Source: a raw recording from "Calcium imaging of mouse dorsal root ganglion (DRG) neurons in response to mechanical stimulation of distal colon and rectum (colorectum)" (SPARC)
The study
The authors remove the mouse colorectum with its nerves and ganglia still connected, stimulate the gut mechanically, then chemically, and image calcium to find which DRG neurons respond and where they lie.

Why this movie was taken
It is one of many recordings collected ganglion by ganglion, and was not chosen for what it shows. It films the T12 ganglion of a female mouse, 29.7 weeks, saline group. VGLUT2 sensory neurons express GCaMP6f (brighter when calcium rises). The stimulus, read from the file name, is probably graded colorectal distension (15 to 60 mmHg steps); onset times are not recorded. Only a small share of the neurons serve the colon. Top: widefield fluorescence, reduced in size. Bottom: same field, aligned, each spot's rise over its baseline relative to its surroundings (black none, white 4%), lightly smoothed. It hides field-wide changes; focus shifts, movement or debris can light it up, and rings or crescents there are probably dust. 175 frames, one in 12 of 2100, about 35 s (timed from this mouse's other recordings); brief events may be missed. Scale not recorded.

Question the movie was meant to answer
Do any neurons in this ganglion change their calcium signal during the recording, and if so, where and when?

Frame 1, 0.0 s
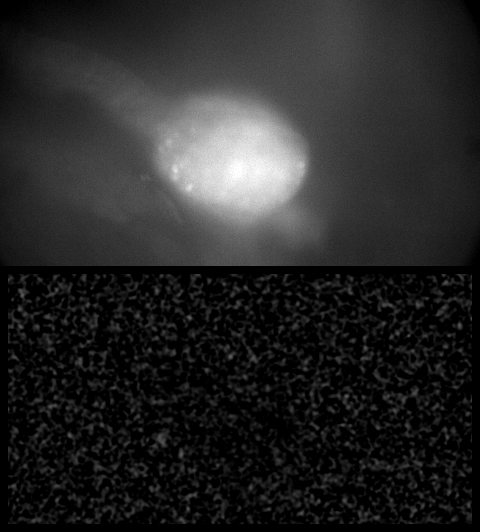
The T12 dorsal root ganglion holds the cell bodies of sensory neurons, wrapped in satellite glia, and appears here as a glowing oval with pale nerve or root bundles leaving both ends. Each neuron sends one axon branch to the periphery and one to the spinal cord. Splanchnic afferents of the colon have their somata in ganglia T10 to L1 (PMC6288476). In such afferents generally, wall stretch opens mechanosensitive channels in the endings, and spikes travel centrally and can invade the soma, where voltage-gated channels admit calcium. GCaMP6f should then brighten quickly; in lumbosacral DRG somata it usually returns to baseline within 1 to 2 s of a spike (PMC6513768). Distension probably tests which of the few colon-serving cells here fire, and at what pressure.

At this moment no neuron shows a convincing calcium rise. The change map is near noise throughout, except for two faint patches of about 1% beside the bright cells at one margin, too weak in a single frame to separate from a small shift of those cells. The ganglion's broad glow sums resting GCaMP6f and out-of-focus light from many stacked somata. A few spots at that margin and one at the opposite edge stand out, probably superficial neurons with high expression or raised resting calcium, perhaps from injury, though autofluorescence is possible. Brightness alone does not mean they are firing.

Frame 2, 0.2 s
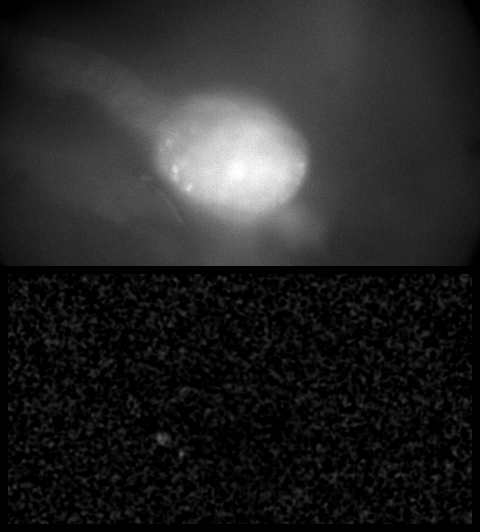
The T12 neurons still give no clear sign of a calcium response. Two faint patches beside the bright superficial cells at one margin, a larger and a smaller one, were already present in the first frame and are unchanged at about 1% above baseline. They stand out better now only because the noise around them has fallen, so no firing onset can be read here.

The pair is spaced much like the bright somata beside it. That fits a slight displacement or focus change of those cells relative to their baseline position. Each patch lies about one soma width or more outward of the nearest bright soma, however, so two separate, dimmer neurons with slightly raised calcium remain possible. A GCaMP6f transient from a burst of spikes would be expected to climb quickly in a soma-shaped spot and then decay, whereas one 0.2 s step cannot show that course.

Elsewhere in the ganglion no soma separates from noise, so if distension has begun, it has not recruited a detectable neuron.

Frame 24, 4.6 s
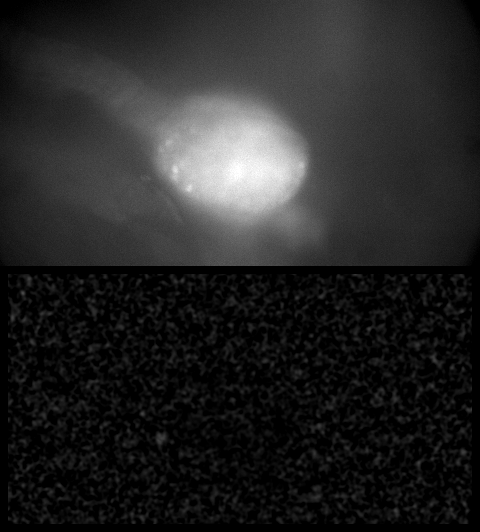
A small spot beside the lower bright superficial soma goes through a brief calcium-like episode, while the rest of the T12 ganglion stays at baseline. The spot dips slightly, regains about 1.5% between 1.8 and 2.8 s, then falls over little more than a second and is lost in noise by about 4.2 s. That fall suits GCaMP6f in a DRG soma, which usually recovers within 1 to 2 s (PMC6513768), so a neuron that fired a few spikes and stopped would look like this. The ganglion hardly moves until the fall is nearly over, and the bright soma next to the spot keeps its brightness, so sideways motion explains this poorly. A change of depth remains possible, and the signal is small.

Its larger neighbour behaves differently. That patch fades by only about a quarter and is still near 1% at 4.6 s. So slow a decline does not look like recovery from a burst. It could be resting calcium settling, bleaching, or slow drift in focus. If distension has begun, it has recruited no other detectable neuron in these frames, though brief transients could be missed.

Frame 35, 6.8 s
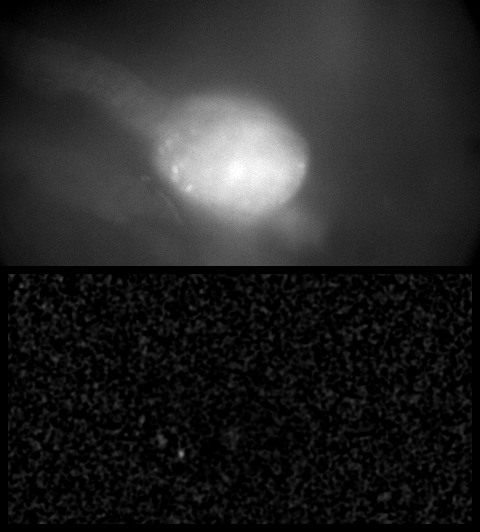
The small spot beside the lower bright superficial soma is brightening again, and more strongly than before. It separates from noise at about 5.6 s and climbs to roughly 2% above baseline by 6.8 s, at the place where it had faded at about 4.2 s. The same neuron is therefore probably admitting calcium a second time.

This rise over about a second is more gradual than a single spike burst would usually give. It would fit repeated firing, with each spike adding calcium before the last has been cleared, as a stretch-sensitive afferent might do while pressure builds. Whether distension has begun is unknown.

The whole ganglion has begun to shift slowly from about 4.2 s, by less than a tenth of a soma width so far. That could be tissue pulled through its attached nerves, and it weakens the calcium reading here. The older, larger patch holds weakly near 1% and does not climb with the spot, so a shift of the whole cell group would have to affect its neighbours unequally. Local tilt or focus drift could still do that, and a faint, diffuse haze over the ganglion's centre at 6.8 s keeps this open.

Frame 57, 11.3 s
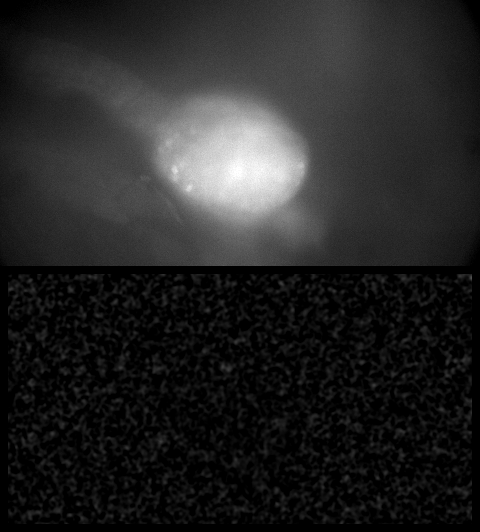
A neuron just inside the ganglion's upper edge brightens as the marginal candidate fades, so two separate places change in turn. The upper-edge signal first separates at about 8.0 s, dips near 9 s, then reaches about 1.3% between 10.2 and 10.9 s, more than twice the noise in a compact, soma-sized spot. It is already falling at 11.3 s. No bright soma lies there to shift, and the signal stays after the ganglion's movement is removed, so a real but weak calcium rise is likely; its slow course would need spaced or repeated spikes.

The marginal spot peaks a little over 2% at about 7.8 s, halves by about 9 s and is lost in noise near 10.3 s, all at one fixed position. GCaMP6f usually clears from DRG somata in 1 to 2 s (PMC6513768), so this fits firing that stopped at about 8 s or tapered off. The ganglion keeps shifting until 8.9 s, after the spot has begun to fall, which argues against simple sideways motion; a local change in depth remains possible.

The neighbouring older patch declines slowly, out of step with both. A weak patch deep inside the ganglion, toward the margin opposite the bright cells, rises at about 7 s and stays at 0.6 to 0.8% until about 11 s. It could be a buried neuron.

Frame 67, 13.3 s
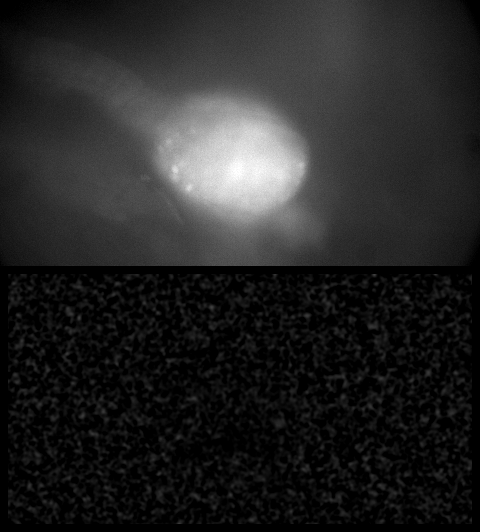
The upper-edge neuron returns to baseline: its signal falls from about 0.8% at 11.3 s to noise by about 12.5 s. That recovery within roughly two seconds of its peak suits GCaMP6f once firing has stopped (PMC6513768), and completes a weak episode of about four seconds.

The marginal candidate stays at baseline through 13.3 s. If it was firing earlier, it has either fallen silent or fires too sparsely to lift somatic GCaMP6f out of the noise. Its neighbour's older patch keeps sinking gradually, to about 0.5% at 13.3 s, with no sharp fall to mark the end of a burst.

The patch inside the ganglion, toward the margin opposite the bright superficial cells, stays on rather than coming and going: it remains near 0.5 to 0.8%, its apparent flicker no larger than the noise. This could be a deeper neuron firing steadily at a low rate, its signal diluted by glow from overlying somata. A dust shadow on the optics lies close by, so an artefact is not excluded. With two sites falling and one weak one holding, nothing here marks a distension shared by several neurons.

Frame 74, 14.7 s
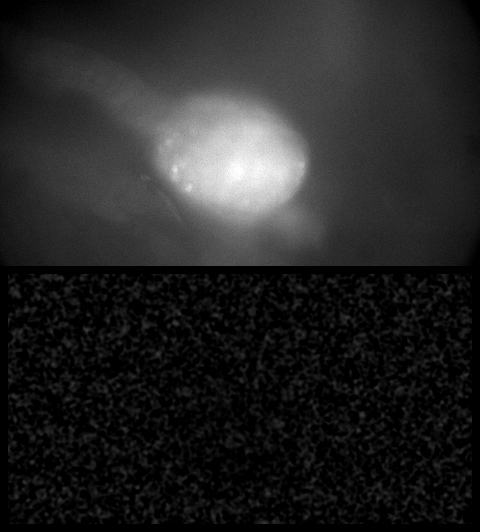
The T12 neurons remain essentially quiet from 13.3 to 14.7 s, with no soma showing a new calcium rise. The upper-edge neuron stays at baseline, and the candidate marginal neuron has been silent for about four seconds, so neither is firing rhythmically.

The weak patch inside the ganglion, toward the margin opposite the bright superficial cells, persists at about half a percent. It dips near 14.1 s and recovers by 14.5 s, a wobble no larger than the noise, so it is better read as one low signal sustained since about 7 s than as separate bursts. A deep neuron with slightly raised calcium would look like this, but so would a fixed bright feature slowly changing focus or the nearby dust shadow.

A slowly adapting stretch afferent would usually keep firing through a held distension. This patch is the only signal with such a duration, and it is too weak to identify as an afferent. Otherwise either the pressure is not raised now or the colon-serving neurons here are silent or undetected.

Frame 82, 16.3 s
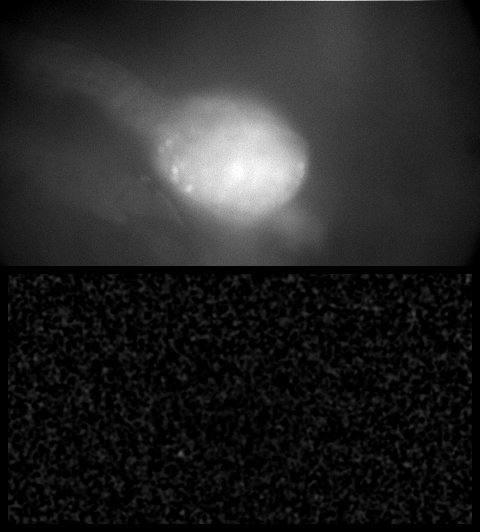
The spot beside the lower bright superficial soma brightens again, but this time while the whole ganglion moves. It rises out of noise from about 15.7 s and is clear at 16.1 to 16.3 s, at about 1%, in exactly the place of its earlier episodes. The same neuron could be resuming firing, with GCaMP6f reporting the first calcium entry.

The onset coincides with movement. Between about 15.5 and 16.4 s the ganglion shifts by a tenth of a soma width, its fastest shift so far, and the older patch next to the spot drops into noise at the same moment. A change in the position or depth of this margin could brighten one place and dim its neighbour without any firing, so these frames cannot establish a response. A climb and decay outlasting the movement would favour calcium.

The weak patch inside the ganglion dips to the noise level at 16.3 s, during the same movement, so its dip need not mean that a neuron stopped firing.

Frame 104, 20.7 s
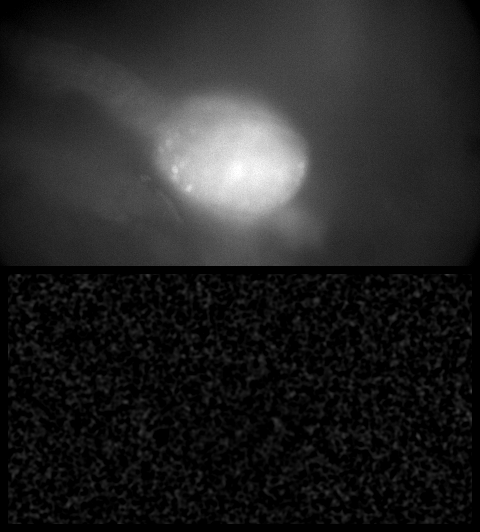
The possible calcium rise beside the lower bright soma does not develop into a clear response. Its spot fades from about 1% at 16.3 s to near noise at 17.5 s, returns to about 0.9% at 18.5 to 18.9 s, then is lost by 19.3 s. Over the same time the ganglion swings first one way, at 16.5 s, and then the other, at 18.5 s. The two brightenings fall on the two extremes of that swing, so movement is the likelier cause here, although two short bursts by one neuron cannot be excluded.

The older patch beside the upper pair of bright cells, fading since the start, has sunk below its baseline from about 16.5 s onward, leaving an area without even noise speckle. The bright somata near it keep their brightness. Slow refocusing of this margin would do this, though resting calcium settling in one cell is possible.

The weak patch inside the ganglion toward the opposite margin is back after its dip and holds at about 0.5 to 0.6% to 20.7 s. Lasting for about 14 s, it is the longest signal in the movie so far, but too faint to call firing. No strong, distension-like recruitment is visible.

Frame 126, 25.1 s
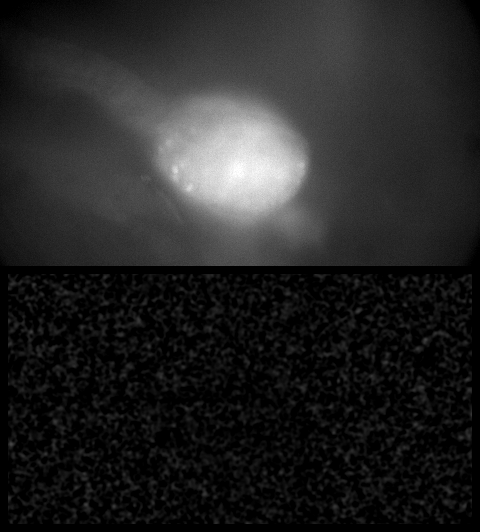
The T12 neurons stay quiet from 20.7 to 25.1 s, and no soma shows a calcium rise that builds or lasts. The weak patch inside the ganglion fades after about 21 s and is down to noise by about 23 s. This ends a low signal of roughly 15 s; a deep neuron that slowly stopped firing would look like this, but so would slow focus drift, and the fading coincides with a new sideways drift of the ganglion. Weak specks near the bright superficial cells at 22.9 s are lost by the next frame and are no larger than the noise.

The candidate marginal neuron has gone about 15 seconds without a convincing repeat, and the upper-edge neuron stays at baseline. The older patch beside the upper bright cells remains below its baseline. The bright somata look slightly more smeared at 25.1 s, yet no signal appears beside them, so this small shift or focus change did not mimic a response; that alone cannot rule out motion earlier.

A held distension would be expected to keep slowly adapting afferents firing. Either pressure is low now, or any colon-serving neurons here are silent, firing too sparsely, or too deep to detect.

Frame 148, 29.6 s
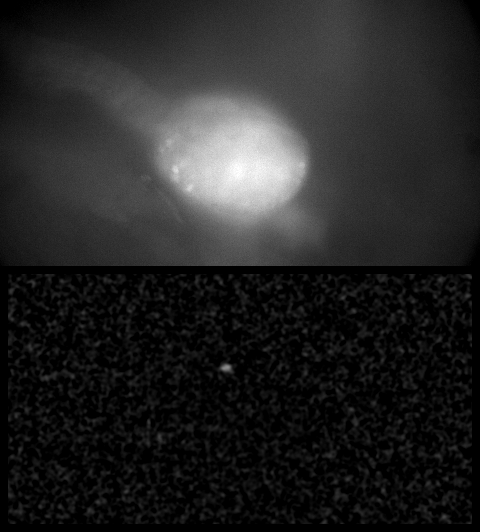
The neuron just inside the ganglion's upper edge is probably entering a second, stronger calcium response, the most convincing so far. Its compact, soma-sized signal lies exactly where the weaker episode peaked at about 10.5 s. It grows out of noise from about 26.5 s, is clear by 27.8 s, holds through 28.8 s and is strongest at 29.6 s, a little over 2% above baseline.

A single spike would usually have faded from GCaMP6f within 1 to 2 s (PMC6513768), so a signal climbing for three seconds probably means repeated firing, with calcium entry outpacing clearance. That would suit a stretch-sensitive afferent during rising or held pressure, but spontaneous firing is equally possible without stimulus timing. The climb is smooth, without the abrupt steps of single spikes, so the spikes are either dense or blurred by the smoothing.

Motion explains this less easily than the marginal episodes: no bright soma lies at this spot, and its neighbours along the same edge do not brighten. A local change in depth at the edge remains possible, since the ganglion is drifting sideways. The older patch near the bright superficial cells also recovers slowly, from below baseline to just under 1%, so this is not the only change, but it is the only one with a compact, rapid rise.

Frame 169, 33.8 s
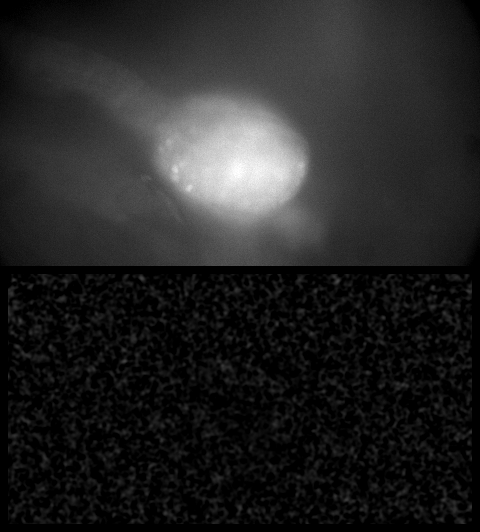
The neuron just inside the ganglion's upper edge passes its calcium peak and declines, but does not fully recover. Its signal is highest near 30 s, about 2.5% at its brightest point, and stays near that level to 31.4 s. It drops quickly to about 1.3% at 32.0 s, then more slowly to about 0.7% at 33.8 s, still just above noise, having stayed in one place for about seven seconds.

The fall takes two to three seconds, a little slower than the 1 to 2 s GCaMP6f usually needs in DRG somata (PMC6513768). Firing probably tapered off, as in an adapting stretch afferent or one following falling pressure; slow calcium clearance after a longer train is also possible. The fixed position argues against drifting debris, though a local change in depth at the edge is not excluded.

The older patch near the bright superficial cells, back after sinking below its baseline, is about 1% between 30 and 31.4 s and then fades slowly to near noise. Its changes take many seconds, unlike firing. With no other soma joining, the upper-edge neuron is the movie's best single-neuron candidate, but its link to distension is unproven.

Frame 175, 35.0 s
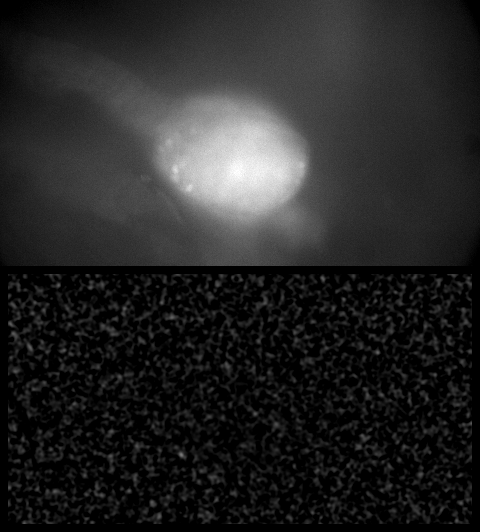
The spot beside the lower bright soma is rising again as the recording ends, at the place of its earlier episodes, but it is too late to call a completed response. It grows gradually from about 33 s, emerges at 34.4 s and reaches about 1.5% at 35.0 s, when noise also rises. The ganglion is almost still at this time, and the bright soma beside it does not brighten, so sideways movement explains the rise poorly. Calcium entry in a neighbouring neuron is possible, but its decay is not recorded and a change in depth is not excluded.

The upper-edge neuron has not finished recovering: its signal holds at about 0.7 to 1% to the last frame, so it may be clearing calcium slowly or still firing sparsely. The weak patch inside the ganglion is returning, and another at the lower edge is newly raised, each near 1% at the end, barely above the noise. Only the older patch near the upper marginal cells fades. Several weak rises at the end of a recording cannot be separated from a late shift in focus.

Overall, the upper-edge neuron, weakly active from about 8 to 12.5 s and strongly from about 26.5 s, remains the best candidate, followed by the marginal one, clearest from 5.6 to 10 s. Neither can be tied to distension, and broad recruitment is not seen.

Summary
The T12 ganglion holds sensory neurons, a few of which serve the colon. In such afferents, stretch normally opens channels in the gut endings; spikes travel centrally, and those entering the soma admit calcium, which brightens GCaMP6f. Nearly all somata here stayed without detectable calcium change for 35 s.

Two compact sites rose and fell, each more than once. A neuron just inside the upper edge rose weakly from about 8 s, reached about 1.3% near 10.5 s and was at baseline by 12.5 s. The same spot rose again from about 26.5 s, peaked at about 2.5% near 30 s, and fell over two to three seconds to a remnant that lasted to the end. Beside the lower bright superficial soma, a small spot was raised at the start and fell by 4.2 s, peaked a little over 2% at 7.8 s and was gone by about 10.3 s. It brightened weakly at 16 to 19 s while the ganglion moved, and was rising again from about 33 s.

Two other signals changed too slowly or weakly to call responses: a patch beside the upper bright somata that sank for 20 s and partly recovered, and one inside the ganglion near 0.5 to 0.8% from about 7 to 22 s.

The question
The movie answers this partly. One neuron just inside the upper edge probably changed its calcium signal twice, at about 8 to 12.5 s and from about 26.5 s onward; the frames from 28 to 31.4 s show it best. A second candidate, beside the lower bright soma, is less secure; its episode at 5.6 to 10 s is shown at 6.8 s. The ganglion was nearly still during most of its first fall and its last rise, but moving during the others. The frames at 14.7 and 25.1 s show no clear response. Earlier work from this kind of preparation counted a transient when the signal rose 3% within 0.2 s (PMC6513768). The rises here take one to three seconds and stay smaller in the smoothed map, so neither is a textbook spike response. Without stimulus times, neither can be tied to distension, and deep or brief responses may be missed.

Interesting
1. The upper-edge neuron brightened twice, about 20 s apart, the second time more strongly and for longer. That could be an afferent driven harder by a second or larger stretch, or spontaneous firing. I am moderately sure of the calcium change and unsure of its cause. Repeating distensions with logged pressure, then silencing the nerve with lidocaine, which stops spontaneous DRG firing in other work (PMC11017743), would test it.

2. The spot beside the lower bright soma returned at one place several times. It lies about one soma width from that soma's centre, and the soma itself hardly changed. It could be a small, intermittently firing neighbour, or tissue changing depth. I lean slightly toward a neuron for the early episodes and toward movement for 16 to 19 s. Full-rate imaging with a calcium-insensitive red marker would separate these.

3. A few superficial somata stayed bright without clear transients at their centres. They could express more GCaMP6f, have raised resting calcium after injury, or be autofluorescent; I cannot choose. Excitation near the calcium-independent wavelength, a viability dye, ATF3 staining and a GCaMP-negative ganglion would help.

